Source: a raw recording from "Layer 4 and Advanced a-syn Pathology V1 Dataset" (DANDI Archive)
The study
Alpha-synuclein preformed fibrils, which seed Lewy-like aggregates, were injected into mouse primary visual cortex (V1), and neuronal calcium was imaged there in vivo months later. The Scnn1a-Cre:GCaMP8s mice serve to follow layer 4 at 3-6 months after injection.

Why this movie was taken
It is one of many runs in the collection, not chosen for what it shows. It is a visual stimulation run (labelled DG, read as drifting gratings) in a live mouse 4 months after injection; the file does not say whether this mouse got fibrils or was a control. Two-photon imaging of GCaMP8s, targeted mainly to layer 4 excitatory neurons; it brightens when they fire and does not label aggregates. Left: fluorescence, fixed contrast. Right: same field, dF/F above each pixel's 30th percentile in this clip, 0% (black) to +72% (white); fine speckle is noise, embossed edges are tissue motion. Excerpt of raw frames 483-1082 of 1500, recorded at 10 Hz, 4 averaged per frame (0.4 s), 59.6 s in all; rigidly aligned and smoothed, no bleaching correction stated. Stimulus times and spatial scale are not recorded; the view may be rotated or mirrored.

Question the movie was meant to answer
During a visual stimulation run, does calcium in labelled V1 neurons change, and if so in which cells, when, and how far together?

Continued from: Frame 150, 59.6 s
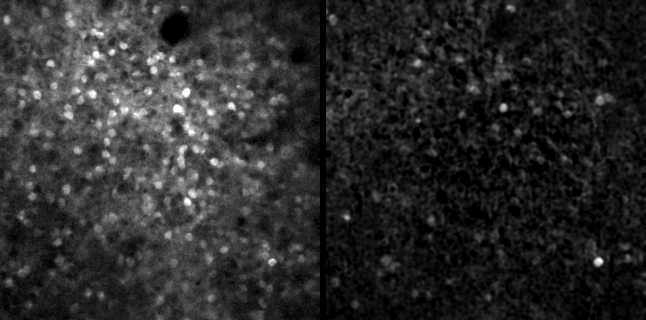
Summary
Layer 4 excitatory neurons in V1 receive thalamic and recurrent input; their spikes admit calcium, which GCaMP8s reports. Here the population stays mostly quiet while small, changing sets of neurons fire, usually for under a few seconds. Several neurons return. The mid-field cell is high from about 29 to 34 s and again from 44.8 to 59.2 s, dimming by 59.6 s. A vessel-side cell fires from 14 to 21 s and again from 50.4 to 54 s. A process-bearing cell far from the vessel is high around 29-33 s and 45-53 s. The neuron strongest at 24.0 s returns at 29-33, 38.8-39.2 and 54-59.6 s. The largest coactive sets, ten or more cells, are at 30.4-32.4 and around 50.8-52.4 s.

Neuropil rises briefly across the whole field, most at 5.2, 8.0, 28.8-29.2, 44.4-44.8 and 48.8-49.2 s, by about 12-17%, and often collapses within 0.4 s. The tissue clearly moves at 29.2 and 48.8-49.2 s, probably with the mouse. Across the movie, however, sideways displacement does not track the neuropil (r about 0.05): 8.0 s has almost none, and 30-32 s has much displacement with neuropil near baseline. Most somata that look dark during the rises keep their raw fluorescence, so they are mainly silent cells outlined by brighter neuropil, not cells lost from focus.

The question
The movie answers this partly. Calcium clearly changes in individual neurons: filled, soma-shaped signals at 24.0, 37.6, 49.6 and 59.6 s stand far above baseline, and several persist while neuropil is dark. The cells are few and scattered, and mostly rise at different times, but about a dozen are active together around 30-32 s, and neighbours rise together at 49.6 s before one mid-field cell continues alone. Neuropil changes together across the field, with about 90% of its variance in one even pattern. Shared input is a plausible source, but the changes are very fast, so illumination and small depth shifts are not fully excluded. Broad changes at least as large occur in a spontaneous run of this mouse a month later, so they need not be visual. Without stimulus times, visual responses and tuning cannot be shown; without treatment status, neither can a pathology effect.

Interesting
1. The mid-field neuron, at baseline at 0.0 and 44.4 s, holds high calcium for about 14 s late in the movie, its second long bout. After the first it fell from the top of the display to near baseline in about 3 s, so repeated spiking is likelier than slow clearance; confidence is fairly high. Unaveraged traces, an uncapped display and targeted recording could decide; comparing fibril and control mice would test any link to pathology.

2. The set active at 30.4-32.4 s partly returns at 50.4-52.4 s: over 121 soma-sized spots the activity ranks correlate at 0.41, against -0.13 to 0.24 after shuffling in time, and at 0.40 without the eight strongest. Both follow bouts of tissue movement, so a shared arousal state, a repeated grating or a similar small depth shift could each explain it. The windows were chosen after seeing the movie, so this is tentative. The set of 24.0 s does not return as a group at 56-59.6 s beyond chance, although single members do. Stimulus alignment and running records across all 1500 frames would test it.

3. Broad neuropil rises sometimes accompany tissue movement and sometimes do not. No rise can be shown to precede movement: at 57.6 s neuropil is still within its ordinary flicker. Pupil and running records, plus a calcium-insensitive red marker to track depth and brightness, could separate arousal, visual input and optical causes.

